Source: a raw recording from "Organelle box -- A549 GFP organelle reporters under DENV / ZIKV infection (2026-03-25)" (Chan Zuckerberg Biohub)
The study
Live A549 human lung adenocarcinoma cells, each well carrying one GFP-tagged organelle marker (NPM1, H2BC21, ACTB, SLC3A2 or G3BP1), were imaged in 3D every 6 h on a spinning-disk confocal, in two uninfected wells, one Dengue-infected and one Zika-infected well. The collection allows organelles to be compared across these conditions.

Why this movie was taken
It is one of 18 uninfected control fields (wells A1 and B1) with this marker; this one is well A1, to be compared with nine Dengue and nine Zika fields. It was not chosen for its content and may be uneventful. Left panel: GFP-tagged NPM1, a nucleolus marker, as a maximum projection that may not span the cells' whole depth (gamma 0.7, fixed contrast, brightest parts can saturate). Right panel: label-free phase of the same field, one plane, reconstructed from brightfield. 0.353 µm per pixel. Only 4 frames, at 0, 6, 12 and 18 h after the first; cells can move, divide or detach unseen between them. No correction was added for bleaching, drift or focus.

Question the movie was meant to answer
Without virus, what do the NPM1 signal and the cells' number, shape and position look like over 18 h, and does anything change?

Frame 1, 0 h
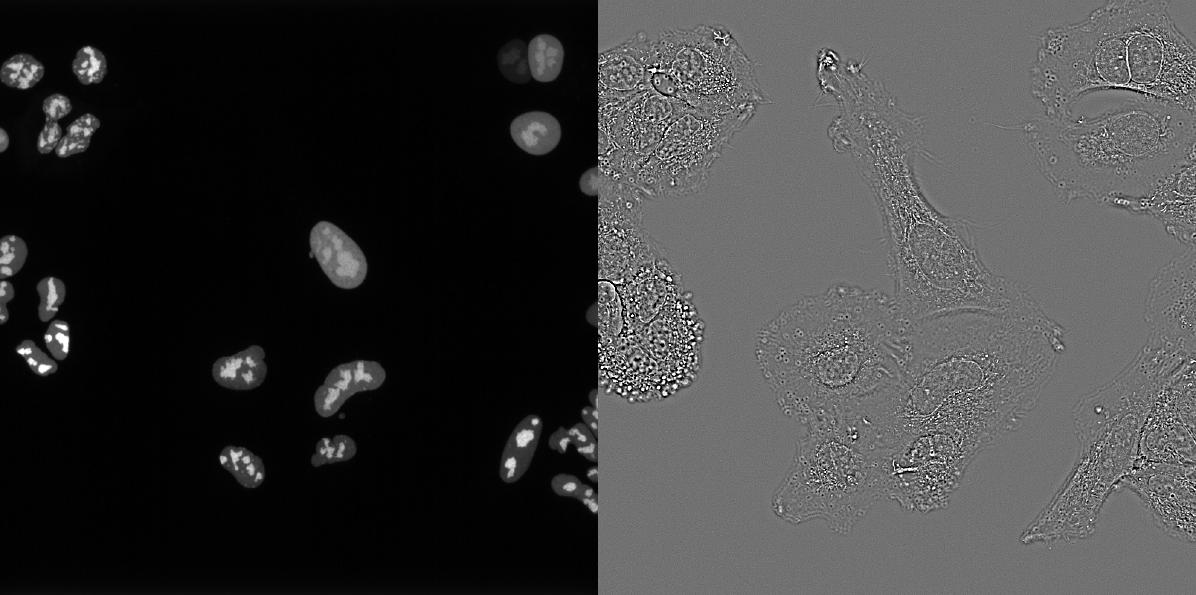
These are A549 lung adenocarcinoma cells growing in loose islands, with NPM1-GFP reporting how each nucleus organises its nucleoli. NPM1 is known to form pentamers that condense with ribosomal RNA and arginine-rich proteins into the nucleolus's outer granular layer, where ribosomal subunits are assembled [PMC4786410]. It also exchanges with a nucleoplasmic pool, so its partitioning can shift with rRNA synthesis, stress or the cell cycle. This uninfected field sets the baseline for judging any nucleolar change in Dengue or Zika wells.

Most cells are in interphase, with NPM1 in several irregular, lobed nucleoli, and no mitotic figure is evident. The upper left cluster, however, has probably just divided: its small, crowded nuclei carry many tiny NPM1 foci between the larger masses, and a faint NPM1-GFP haze still fills the cytoplasm around the closest ones. Daughter nuclei are known to gather nucleolar proteins first into prenucleolar bodies up to 1 µm across [PMC3347620], so these cells look like early G1; stress that fragments nucleoli is a weaker alternative.

Cells differ in other ways. The large nucleus of the elongated central cell and those at upper right hold much NPM1 in the nucleoplasm with weak nucleolar contrast; expression level, cell-cycle stage or mild stress could explain this. Lobed nuclei and small NPM1-positive bodies beside two of them, probably micronuclei, fit an aneuploid cancer line. Most cells are flat with thin lamellae, but the lower cluster at the left edge has a thick, vesicle- or bleb-studded margin, possibly stressed or poorly attached.

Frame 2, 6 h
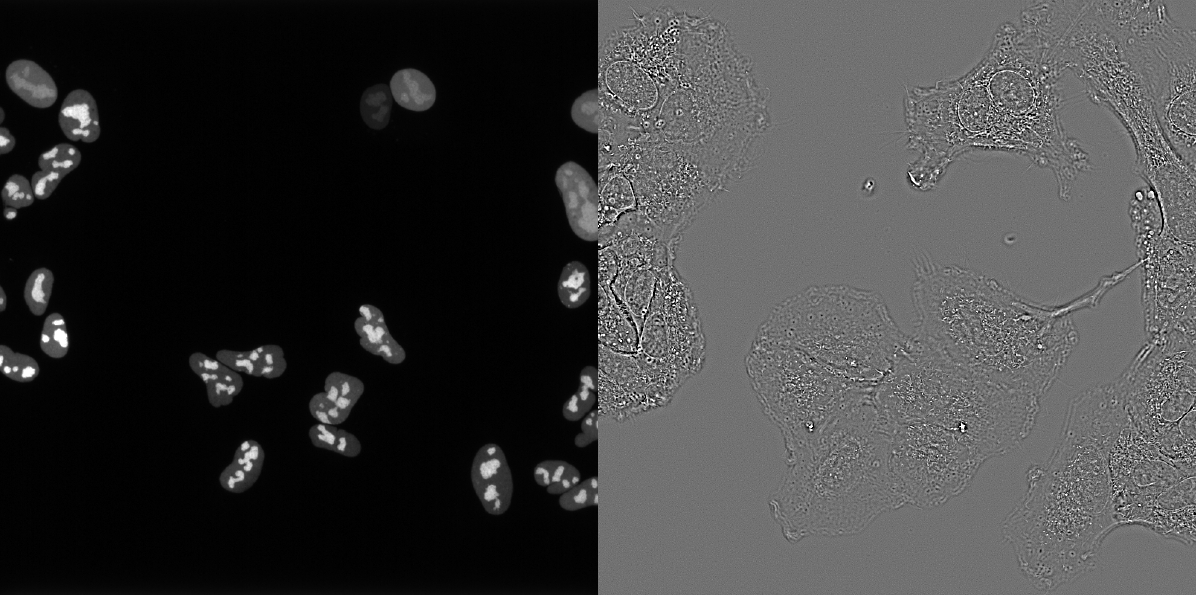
The upper left cells appear to have finished rebuilding their nucleoli: the scattered foci are largely gone, NPM1 sits in a few thick masses, the nuclei are larger and the cytoplasmic haze has cleared. This fits cells leaving early G1 as they reimport NPM1 and gather prenucleolar bodies into nucleoli; nucleolar coalescence takes hours in other human cells [PMC6879204]. Individual nuclei cannot be matched with certainty, and a nucleus with diffuse NPM1 has moved in beside them.

Cells also migrated, spread and probably divided. The central island goes from four readable nuclei to six, including close, similar-looking pairs, which fits one or two unseen mitoses, although cells moving in could also explain it. The added nuclei already have well-formed nucleoli, as expected if any division came early in the interval.

The elongated cell has left the centre. A large nucleus with the same diffuse NPM1 now lies at the right edge, almost 90 µm away, so it probably crawled there, and a thin strand joins the island to the cells on that side. The unequal dim-and-bright pair at upper right moved inward together and now lies inside one star-shaped cell outline, so the cell is probably binucleate. The bright nucleus still exceeds the dim one, but by about 3.7-fold rather than 5-fold.

The lower left cluster has lost most of its blebbed margin and spread, weakening my earlier suggestion of poor health. No mitotic figure or clear death is visible.

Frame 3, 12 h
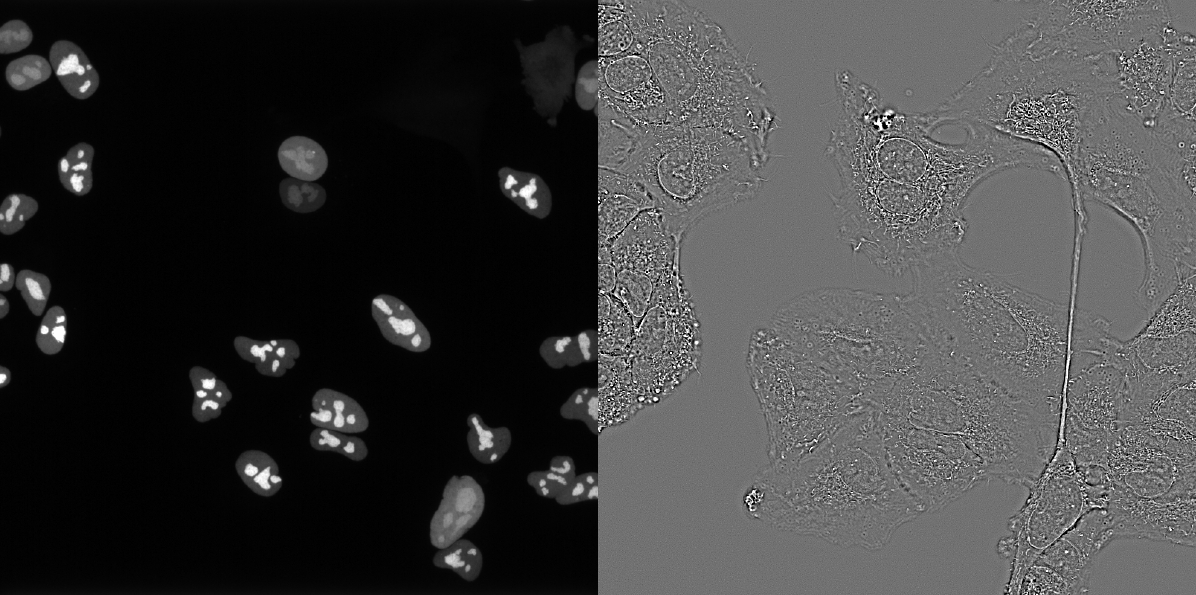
The cells kept crawling, and one at lower right probably divided. Where one large nucleus of about 270 µm² lay, two nuclei of about 180 and 160 µm² now flank an arriving one, with the same nucleoplasmic NPM1 level as before; immigration remains possible. The central island still has six nuclei. Several are smoother ovals with nucleoli in fewer, thicker masses, which fits slow fusion of liquid-like nucleoli, although nuclear rotation could mimic it in projection.

A large nucleus at the bottom carries the diffuse NPM1 seen earlier at the right edge. If it is the same one, it travelled about 120 µm in 6 h and its NPM1 pattern is a stable trait. A taut tail more than 100 µm long joins its cell to an upper cell body; either cell may own it, its rear or its margin having failed to detach.

That upper body and a brighter neighbour have newly filled with NPM1-GFP throughout, and neither shows a nucleus in GFP or phase. Mitotic cells disperse NPM1 similarly in neighbouring control cultures, but no chromosome plate or rounding is visible here. They may instead be anucleate fragments, perhaps from a torn cell or failed division, with no nucleus to import NPM1; dying cells would be another reading.

The unequal pair rotated and moved toward the island in its shared outline. The dim nucleus gained NPM1 and the bright-to-dim ratio fell to about 2.8, as expected if shuttling NPM1 slowly equalises two nuclei in one cytoplasm. The lower left margin is beaded again, so this varies without obvious death.

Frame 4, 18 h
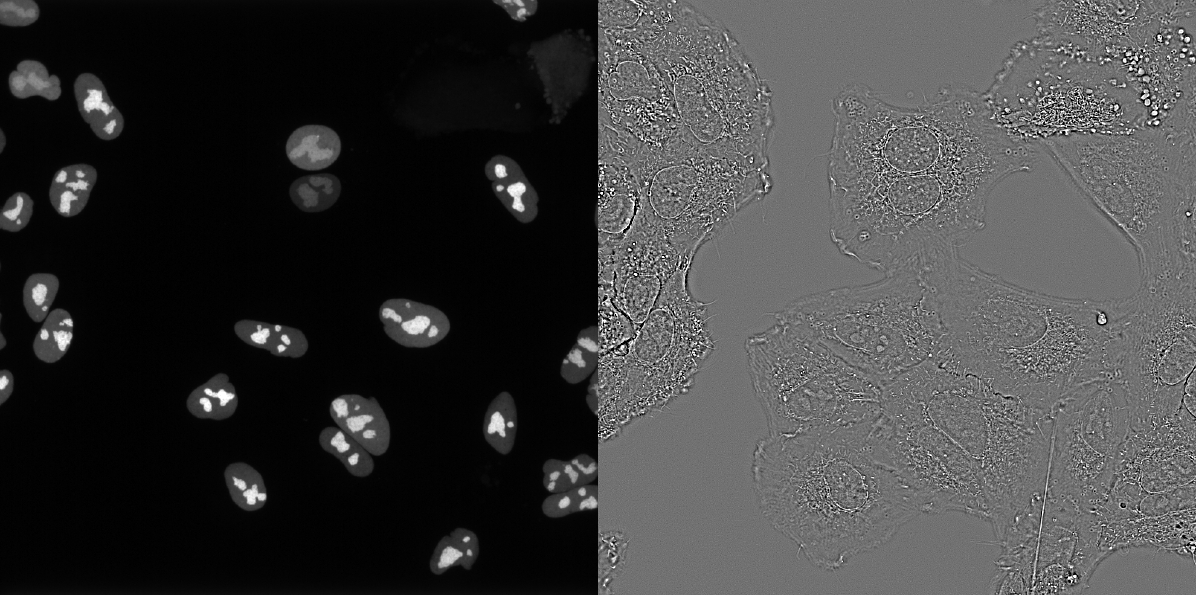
The two upper-right cell bodies without a visible nucleus are now in trouble: their borders are studded with round bodies, and their NPM1-GFP still fills the interior. On the brighter one, the bodies along the margin carry the same GFP, which fits blebs filled with cytosol better than lipid droplets. Anucleate fragments of cut cells are known to bleb vigorously in other systems [PMC4552846], so loss of the nucleus is one explanation and cell death another; no viability signal separates them. Damaged cells with dispersed NPM1 can therefore appear without virus.

Elsewhere the cells moved without evident division. The central island still has six nuclei, and most of their nucleoli are recognisable individually. Two previously lobed nuclei smoothed, and the one beside the island gathered its elongated NPM1 mass into a compact body, consistent with a changing nuclear shape and slow condensate coalescence. Rotation may contribute, and an upper-left nucleus became more lobed, so this is not a field-wide trend.

The diffuse-NPM1 nucleus is gone from the bottom of the field, probably carried out of view. The long tail has largely disappeared, leaving a short straight remnant, so it released or broke. The upper body at its other end now has a straight retracted edge, so the tail may have belonged to that body instead.

The unequal nuclei share a broader, well-spread outline, strengthening the binucleate reading. The bright one still exceeds the dim one about 2.7-fold, so their approach to equality has nearly stopped over this interval.

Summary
NPM1 condenses with ribosomal RNA and proteins in the outer layer of nucleoli and exchanges with a nucleoplasmic pool, so its pattern reflects nucleolar organisation but does not directly measure ribosome output. Most of these A549 cells were in readable interphase at all four times, with lobed or multiple nucleoli. At 0 h the upper-left cells had small nuclei full of fine NPM1 foci and a faint cytoplasmic haze, probably early G1; by 6 h nucleoli there were consolidated. From 0 to 6 h the central island rose from four nuclei to six, through unseen division or immigration, and then held. A lower-right nucleus was probably replaced by two daughters by 12 h. The lower-left cluster spread from a beaded mass, with some beading back at 12 h. The elongated cell with diffuse NPM1 left the centre; its probable nucleus was at the right edge at 6 h, near the bottom at 12 h and absent at 18 h. A tail over 100 µm long crossed the gap at 12 h and was mostly gone by 18 h. Two cell bodies without visible nuclei filled with NPM1-GFP at 12 h and blebbed by 18 h.

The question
The movie answers this partly. Uninfected cells keep NPM1 mainly in nuclei, concentrated in nucleoli to differing degrees, without field-wide loss or dispersal; nucleoplasmic brightness shows no steady fading. There are exceptions: apparent post-mitotic cells with faint cytoplasmic NPM1, and two bodies with NPM1-GFP throughout. Other uninfected fields also contain cells with cytoplasm-filling NPM1, apparently in or just after mitosis, so scattered dispersal alone is not a virus signature. Visible nuclei number roughly 25–29 throughout, counting those cut by the edges, so there is no clear net growth or loss. Division, death and traffic across the edge cannot be fully separated at 6 h spacing. Position and shape change most as cells migrate, spread and retract. The upper-left coarsening after 0 h is best explained by mitotic exit; later coarsening is only suggestive because nuclei rotate and the projection may miss depth. One field cannot define normal variation.

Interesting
1. Two unequally bright nuclei travel together from 0 to 18 h, clearly inside one outline from 6 h. Their mean NPM1 ratio falls from about 5 to 3.7 and then 2.8, mostly because the dim nucleus brightens, and stays near 2.7 at 18 h. They may form a binucleate cell, perhaps by fusion of unequal cells, whose shuttling NPM1 partly equalises. I am fairly confident of the shared outline and narrowing, less so of the cause. A membrane stain, full-depth stacks and photobleaching of one nucleus would test it.

2. At upper right, two bodies without a visible nucleus hold NPM1-GFP throughout at 12 and 18 h, and the brighter one's blebs carry it too. They may be anucleate fragments from a torn cell or failed mitosis that cannot import NPM1, or dying cells; autofluorescence is less likely for the brighter one but not excluded. I am confident the signal is present, not of its source. Untagged controls, DNA and viability dyes, and imaging every few minutes would separate these.

3. A few nuclei keep much NPM1 in the nucleoplasm across frames. This may reflect high expression, ploidy or reduced rRNA synthesis. Persistence is likely, the cause unknown. Nascent-RNA labelling with DNA content and total NPM1 would test it.

